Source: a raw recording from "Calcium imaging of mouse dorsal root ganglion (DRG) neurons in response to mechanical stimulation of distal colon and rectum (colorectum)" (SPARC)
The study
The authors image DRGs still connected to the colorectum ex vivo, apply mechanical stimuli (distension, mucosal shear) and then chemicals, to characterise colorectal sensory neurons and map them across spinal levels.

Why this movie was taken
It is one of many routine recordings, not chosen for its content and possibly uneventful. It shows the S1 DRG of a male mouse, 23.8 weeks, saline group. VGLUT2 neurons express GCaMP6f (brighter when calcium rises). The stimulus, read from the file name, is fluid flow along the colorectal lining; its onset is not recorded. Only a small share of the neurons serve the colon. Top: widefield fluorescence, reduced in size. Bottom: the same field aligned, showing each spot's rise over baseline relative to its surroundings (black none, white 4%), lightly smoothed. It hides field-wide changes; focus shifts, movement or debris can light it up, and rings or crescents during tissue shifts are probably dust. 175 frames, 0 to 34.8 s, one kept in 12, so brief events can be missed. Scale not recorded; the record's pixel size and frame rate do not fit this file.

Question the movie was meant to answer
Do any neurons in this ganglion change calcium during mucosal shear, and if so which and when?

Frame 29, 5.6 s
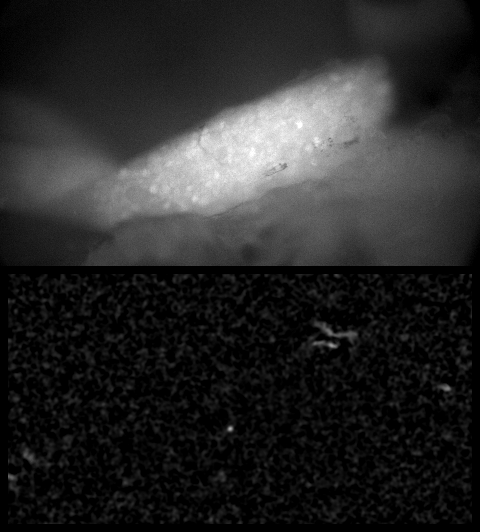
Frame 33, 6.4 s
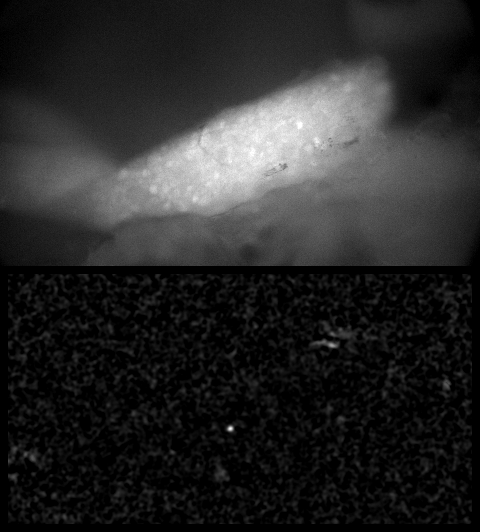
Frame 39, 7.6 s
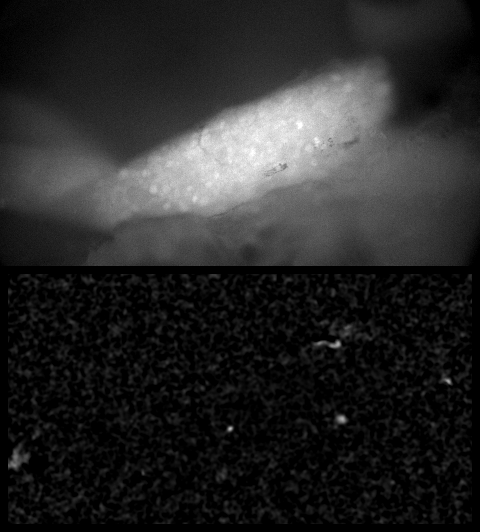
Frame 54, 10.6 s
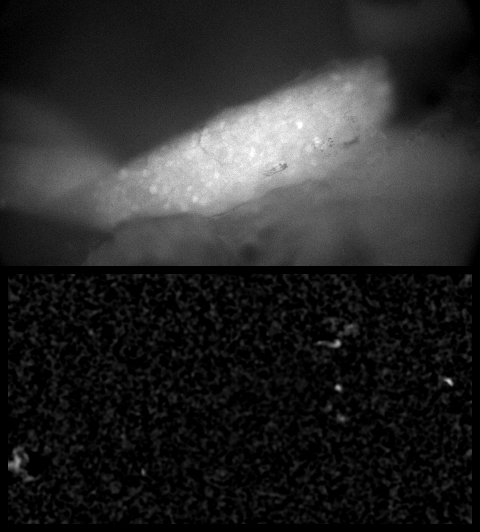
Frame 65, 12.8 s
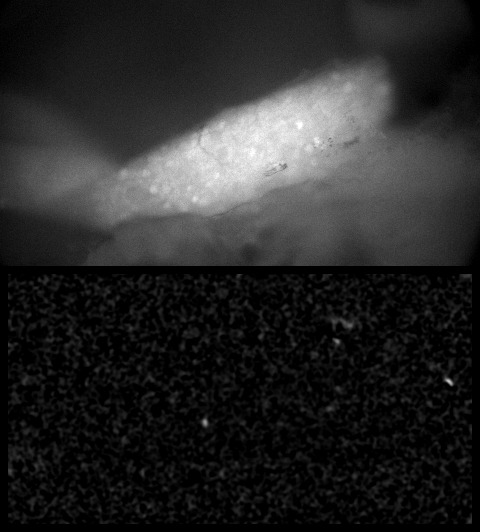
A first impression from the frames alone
A soma-sized neuron starts its main activity about 1.5 s after the ganglion is tugged. Frames: the round, soma-wide spot flickers weakly before 5 s, then is clear by 7.0 s, peaks near 6% around 8.4 s, fluctuates, and fades by about 12.4 s while the ganglion stays in register. The notes report similar timing after a tug in a second shear recording and larger rises in distension recordings. Inference: it may be a colorectal afferent that answers both shear and distension, adapting over several seconds. Pre-tug flicker and a weaker return at 21-24 s leave ongoing firing open.

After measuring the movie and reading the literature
One sacral neuron active in flow and stretch
One nerve cell in a mouse sacral ganglion fired strongly when the gut was probably being stretched, and in two of two fluid-flow recordings its main burst also began about one second after the tissue shifted, but two trials are too few to show that the flow caused it.

The observation is real; its link to flow is not established. A round spot on the lower flank of this sacral ganglion brightens after the tissue jumps. Measured from the raw panel, it peaks at 6.1% at 8.4 s, stays above threshold from 6.8 to 12.4 s, and fades while the ganglion remains displaced. Its surroundings stay flat and it does not follow residual motion. The contrast panel, smoothing and frame excerpting could not have produced it, though 0.2 s sampling blurs latency.

The cell also flickers before the tug, being above threshold in 44% of pre-step samples, and returns weakly until about 24 s. Tested by shifting its trace in time, the main movie alone is not convincing (p 0.05-0.50 over windows and step times). A second flow run, silent before its step, active 1.0 s after it and peaking at 7.8%, gives 0.011-0.074; jointly 0.006-0.15. An earlier joint value near 0.001 used a gap chosen after viewing and is withdrawn. Still, of ten sites measured only this one rises after the step in both runs, and none of 492 random sites matches it. The two runs are separate: four other cells bright in the first are quiet in the second.

The firmer result is distension. At the same spot, by centre and footprint, 4 of 4 later steps in 2 of 2 runs give means of 10 to 28%, while earlier steps give about 2.5% in one run and no clear response in the other. Step times are inferred from motion and pressures are not recorded. A blind test for rises across all four steps is not significant (p 0.28, 0.19), which fits a cell that answers mainly the later steps but does not support it independently.

I therefore take this one cell as a probable colorectal afferent sensitive to distension (about 0.85), and flow as a likely but unproven second drive (about 0.6). If flow drives it, pressure or wall stretch is as plausible as mucosal shear. Bursting from afterdischarge or contraction remains open; the 2021 recipe lists no nifedipine, unlike that of 2019. Adaptation cannot be separated from bursting.

Neurons answering both stimuli are a named class in the source paper, in the nearest earlier survey, PMC6513768, and in a review. What is left is small: that survey found the class absent from S1, and this single S1 cell was active in both protocols while ignoring the early steps of one distension run. Recorded pressure during flow, more flow trials and full-rate traces would decide it.

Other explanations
1. Muscular (stretch) afferent driven by pressure or wall stretch that accompanies flow. For: strongest at the later distension steps; the flow step moves the ganglion about as much as distension. Against: in Lyr0 the first two steps gave nothing clear while flow gave 6%, so flow would have to exceed the second pressure. About 0.35.
2. True dual (muscular-mucosal) afferent. For: responds in both protocols, in Lyr1 at all four steps. Against: no clear response to the first two Lyr0 steps, so it fails the published all-four-pressures rule there; no test isolates the mucosa. About 0.25.
3. Ongoing, afterdischarge or contraction-linked bursting that happened to follow the tug in a distension-sensitive cell. For: pre-step flicker, later returns, joint p no better than 0.006-0.15; the 2021 Krebs recipe lists no nifedipine, the 2019 one does. Against: silence before the step in the second run and after both step-backs. About 0.35.
4. Movement, focus or dust artefact. Against: step-backs and the early Lyr0 steps give no signal, no correlation with motion, round fixed footprint. About 0.02.
5. Two overlapping cells at one site. Footprints argue against; widefield cannot exclude it. About 0.03.

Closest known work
Nearest: PMC6513768 (Guo 2019, opened): same group, mouse line and stimuli, 791 neurons. Same: single DRG somata answering shear flow and/or distension, with a muscular-mucosal class (18.4% in L6). Differs: it reports that class absent from S1 (mucosal 19.7%, LT 34.8%, HT 45.5%); its Krebs contained nifedipine and indomethacin. Left as new: at most one S1 cell active in both protocols, not shown to be flow-driven.
PMC7991386 (opened): same preparation and classes, pooled by pathway in its text.
PMC6288476 (review, opened by keyword): muscular/mucosal afferents are a known pelvic-only class in mouse, about 25% of mechanosensitive pelvic afferents, low distension threshold, also sensitive to contraction. Differs: this cell is driven mainly by later distension steps.
PMC4983623 (not opened): lead only.

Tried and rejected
- Motion or dust artefact: rejected.
- Lyr0 and Lyr1 as one event filmed by two cameras: rejected; other cells and fine motion do not match. Mean-image correlations indicate two focal planes (same Lyr 0.97, cross-Lyr 0.86-0.89). For this cell alone the traces correlate 0.58 at the 2.4 s lag, which fits a repeat but would also fit shared recording.
- My own p of about 0.001: withdrawn as depending on a gap chosen after viewing.
- Rhythmic firing: spectral peaks differ between runs; not claimed.
- Other shear-locked cells: F and H rise after the tug in the main movie (p = 0.114, 0.011) but not in the second (0.754, 0.143).
- Other ganglia: L2 shear gave one peak just above cutoff with slow drift; S1 zymosan distension mostly motion-edge spots; neither informs this cell.
- Processing: the local-contrast panel, its time smoothing and the one-in-12 excerpt cannot have made the bout, since it is in the unsmoothed top panel. The excerpt can hide brief events and limits timing to 0.2 s. The panel clips the distension peaks, so amplitudes come from the raw panel.
- Literature searches found no paper on shear latency or an S1 shear-plus-high-threshold class.

